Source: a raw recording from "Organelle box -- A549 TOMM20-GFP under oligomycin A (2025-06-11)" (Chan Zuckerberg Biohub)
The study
Live, uninfected A549 human lung adenocarcinoma cells, endogenously GFP-tagged at TOMM20 (mitochondrial outer membrane), are given oligomycin A (0.5 or 5 µM), which blocks mitochondrial ATP synthase, or the vehicle DMSO, 3 h or 21 h before the first frame. Each of the six conditions has one well with nine fields, which may overlap and are not independent replicates.

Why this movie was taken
It is one field of well 05, given 0.5 µM oligomycin A 3 h before the first frame; nobody chose it for what it shows. Top left: TOMM20-GFP. Top right: brightfield, one plane. Bottom left: nuclear stain. Bottom right: merge, GFP green and nuclei magenta. Spinning-disk confocal, 0.349 µm per pixel. Only 3 frames, at 3, 4 and 5 h after treatment, so cells can move, divide or detach unseen between them; there is no frame from before treatment. GFP is a maximum projection that may not span the whole cell depth. Fluorescence is reduced in size and shown at fixed contrast with gamma 0.7; the brightest parts can saturate. Bleaching, drift and focus are not corrected.

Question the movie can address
What do the mitochondria, nuclei and overall form of the cells look like 3 to 5 h after 0.5 µM oligomycin A, and does anything change between frames?

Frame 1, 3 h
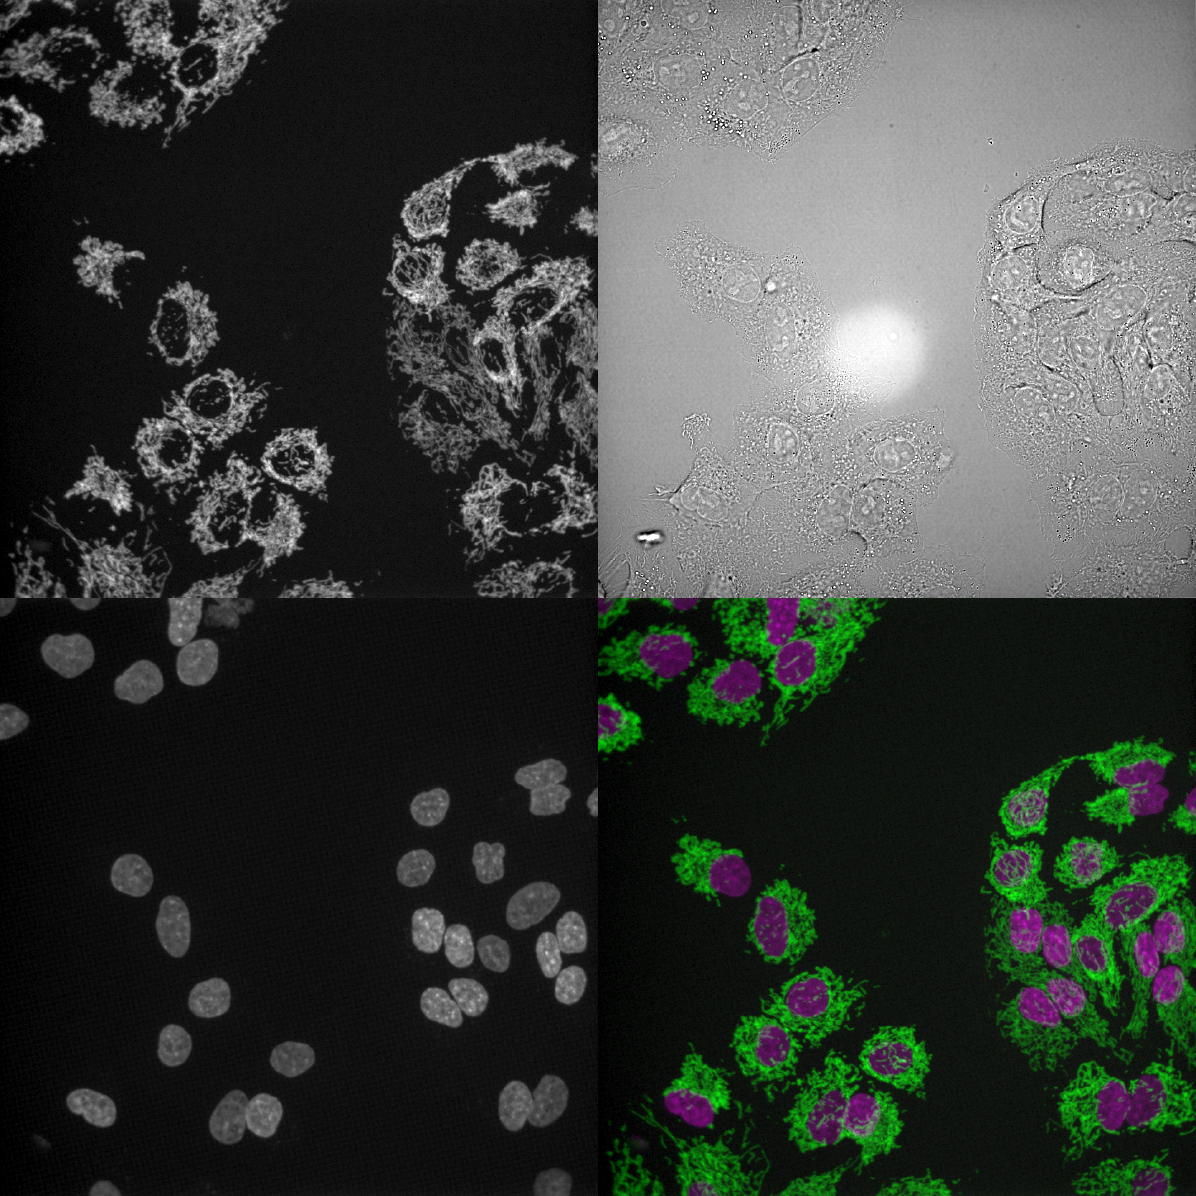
These A549 lung adenocarcinoma cells carry GFP on TOMM20, a receptor of the outer-membrane import machinery, so the signal outlines mitochondrial shape and distribution but does not report membrane potential or ATP. Normally, respiration pumps protons across the inner membrane and ATP synthase uses their return to make ATP, while fusion, fission and transport along microtubules keep reshaping the network. Oligomycin A blocks the synthase's proton channel. In other cells this slows respiration, tends to preserve or raise membrane potential and shifts ATP production to glycolysis; energy stress can also promote fission through AMPK and DRP1. The experiment asks whether that block reshapes mitochondria or harms the cells.

After 3 h, the cells remain attached and spread, in islands and looser groups, with oval or lobed interphase nuclei and visible nucleoli; none is clearly mitotic or has the condensed, fragmented chromatin of apoptosis. Most mitochondria form dense networks of short tubules around the nucleus, sometimes gathered to one side, so fragmentation is not wholesale. Within the crowded island, several cells have dimmer TOMM20 and longer, looser filaments, alongside brighter nuclei, probably reflecting differences between cells in tagged-protein level or cell state. Without an earlier frame, none of these features can be attributed to oligomycin.

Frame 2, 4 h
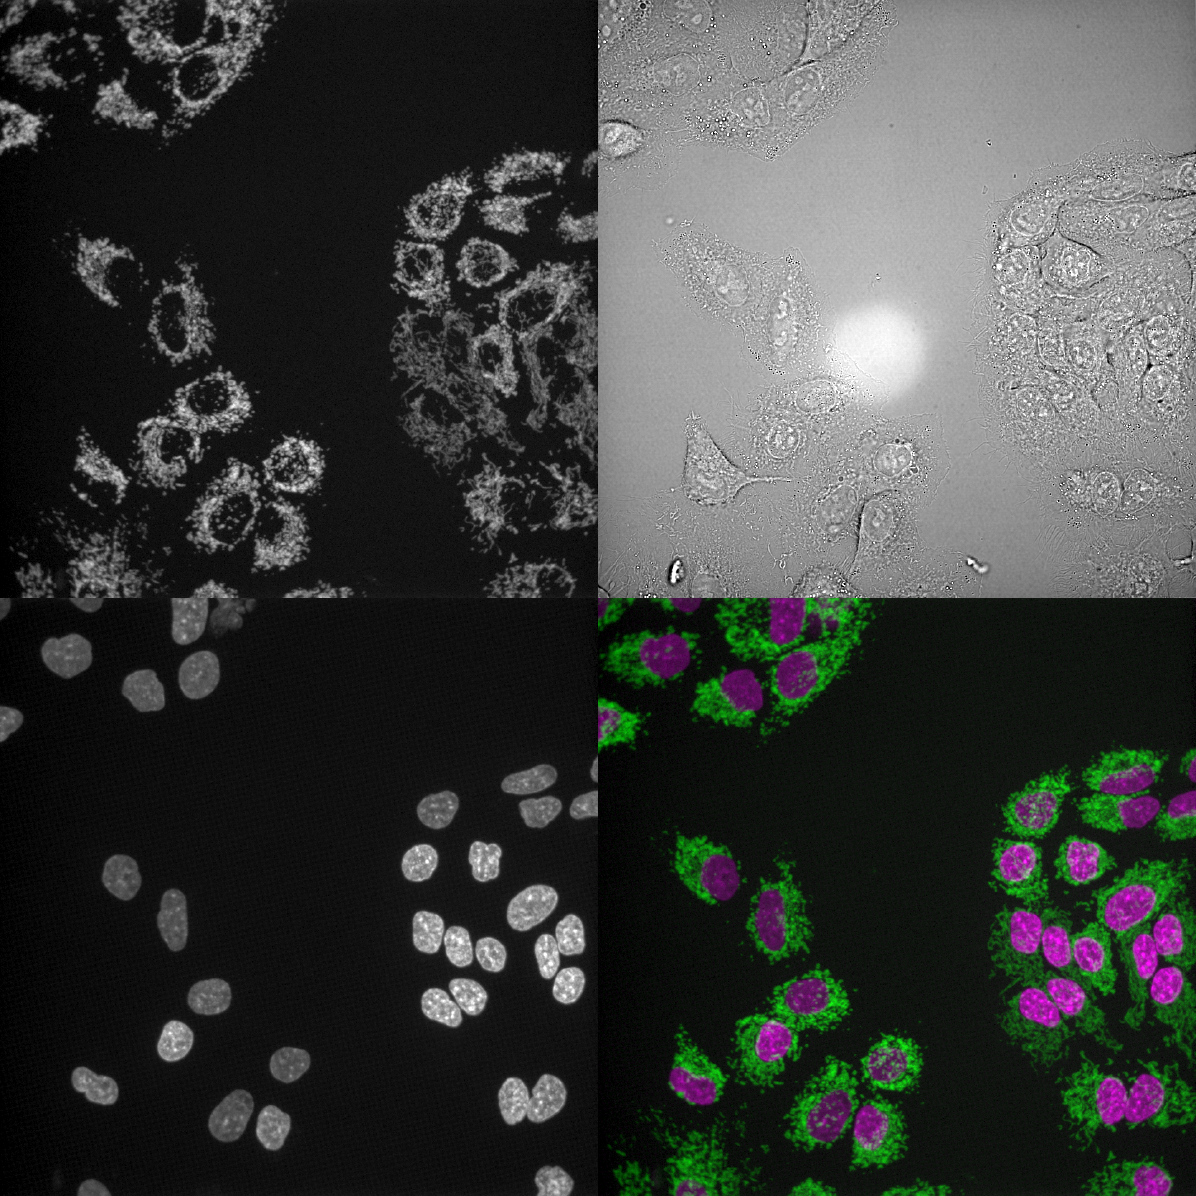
The mitochondrial network breaks into shorter pieces over this hour. In most TOMM20-bright cells, the tubules seen at 3 h give way to dots and short rods, with separate fragments at the cell edges, while the dimmer island cells and the lower pair keep more filaments. Mean length of connected network falls by about 30%. Fission has probably outpaced fusion. In other cells, energy stress can drive this through AMPK, MFF and DRP1 (PMC11451547); oligomycin can also trigger OPA1 cleavage, but did so only in respiring, not glycolytic, RPE1 cells (PMC4021475). A vehicle-treated field imaged the same way also shortens, about half as much, so light or culture stress probably contributes and oligomycin may add to it.

Dye rises in about half the nuclei, 1.5- to 3-fold through most of the island and the lower pair, with sharper chromatin spots and only about 5% loss of nuclear area. Most left-hand and upper-left nuclei barely change. Uneven dye uptake is the simplest explanation; differing efflux is possible, since a minority of A549 cells pump out Hoechst-type dye (PMC6000669).

Most cells remain spread, but the first contraction has begun: a cell at the left edge starts to round, and a lower-left cell narrows, leaving a taut tail where it had been spread. Some touching nuclei separate. No nucleus looks clearly apoptotic.

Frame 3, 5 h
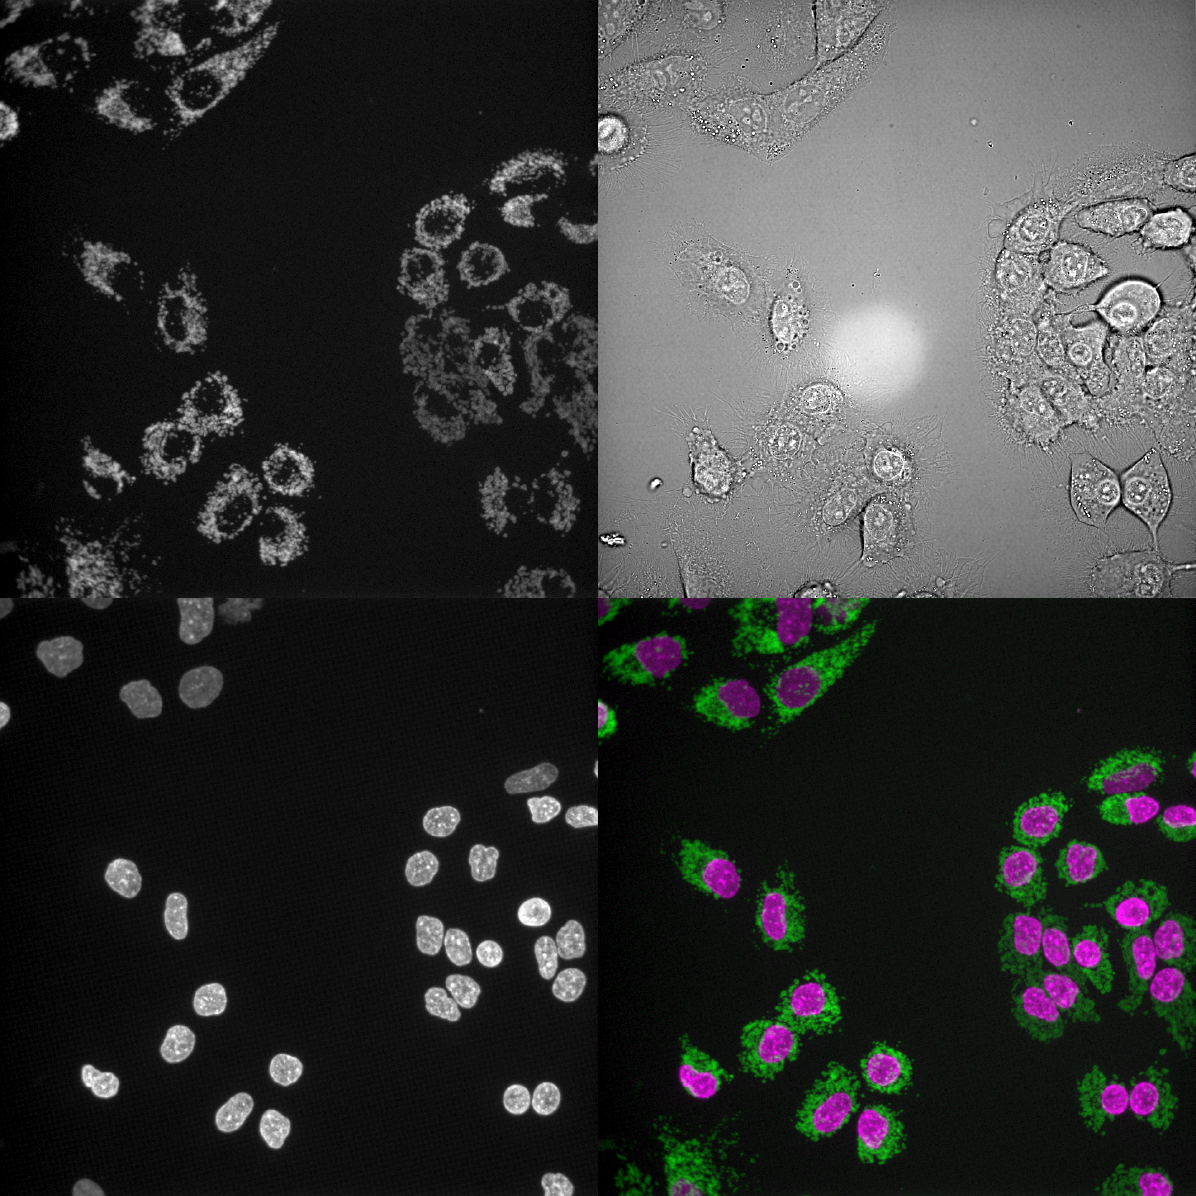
Many cells now pull in their edges and their nuclei compact, which points to spreading stress. Upper-island cells, the lower pair and the left-hand cells contract to angular or rounded bodies, leaving fans of thin retraction fibres; the left-edge cell finishes rounding, and the lower-left cell withdraws its tail and bears small surface blebs. Actomyosin tension probably wins over weakened adhesion and protrusion. Falling ATP could weaken both, but a vehicle field imaged alike also contracts, so oligomycin need not be the cause.

Nuclear area is now about a quarter smaller than at 3 h, and about half in the large island nucleus and the lower pair. In these early-stained nuclei total dye no longer rises, so their brightening reflects chromatin packed into a smaller area. In most left-hand nuclei total dye roughly doubles, so late uptake adds to compaction. Lost spreading could flatten nuclei less, but early dying is possible. A nucleolus in the rounded island cell argues against mitosis.

Mitochondria become coarser, swollen-looking dots, and the dim island cells lose the filaments they had kept. TOMM20 falls to about half its 3 h signal, as in the vehicle field, so shared bleaching is likely.

The upper-left cells mostly stay spread, with larger, dimmer nuclei. Dye at 4 h, however, does not predict who contracts: several of the brightest island nuclei shrink little. No nucleus has fragmented.

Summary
TOMM20 marks the mitochondrial outer membrane, so GFP reports mitochondrial shape and position, not ATP or membrane potential. Oligomycin blocks the proton channel of ATP synthase. In other cells this slows respiration and increases reliance on glycolysis, while energy or inner-membrane stress can tip the balance from fusion to fission.

At 3 h, the A549 cells were spread and attached, with interphase nuclei and mostly tubular mitochondrial networks. By 4 h, most networks had broken into dots and short rods, though dim-TOMM20 island cells kept more filaments. About half the nuclei, mainly in the island, stained more brightly with little shrinkage, and a few cells had begun to contract. By 5 h, mitochondria were coarser dots, the dim cells had lost most filaments, and many cells had contracted, leaving retraction fibres. Nuclei had lost about a quarter of their area, a few about half, while most upper-left cells stayed spread with dimmer nuclei. Fragmentation thus preceded most contraction and nuclear compaction. No nucleus visibly fragmented, so stress is clear but death is not established.

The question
The movie answers the descriptive question clearly: all three frames show change, from tubular mitochondria and spread cells, to fragmented mitochondria and unevenly brighter nuclei, to coarse dots, contracted cells and compacted nuclei. It does not show that oligomycin is the cause. One DMSO field with the same timing also shows contracting cells, a 2.7-fold rise in nuclear dye by 5 h and TOMM20 falling to half, so much of the decline is probably shared imaging, dye or culture stress. Its nuclei shrink less (about 14% against 23%), and its networks shorten by 16% in the first hour, against 29 to 41% in this field and two others from the same well. Oligomycin may therefore make mitochondria more prone to fragment, but one vehicle field is too few to settle it.

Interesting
1. Mitochondria were about as tubular after 3 h in 0.5 µM oligomycin as in the DMSO field, then shortened within the first imaging hour in both, more with drug. In one 5 µM field they were already short at 3 h. Imaging probably triggers much of the change here, with the drug sensitising; blue light causes fission in retinal neuronal cells (PMC6277708). My confidence is moderate. Compare DMSO and oligomycin fields first exposed to light at 5 h, and score all nine fields per well.

2. Nuclear dye rose early in the island, late in the left-hand cells and hardly at all in the upper-left group. Dye load at 4 h did not predict contraction: several early-bright nuclei shrank little, while nuclei that shrank most brightened most from 4 to 5 h, partly because the same dye was packed into less area. Dye toxicity remains possible, since stressed cells may also take up or retain more dye. Vary dye and light doses, omit the dye, and inhibit ABCG2.

3. Dim-TOMM20 island cells kept filaments longer. They may have less fission, more fusion or a different metabolic state; oligomycin cleaves OPA1 in respiring but not glycolytic RPE1 cells (PMC4021475), so a glycolytic state is one candidate. Confidence is low, because dim crowded cells are harder to resolve. Sort cells by GFP, image them in three dimensions with an independent mitochondrial marker, and measure DRP1 recruitment and OPA1 processing.

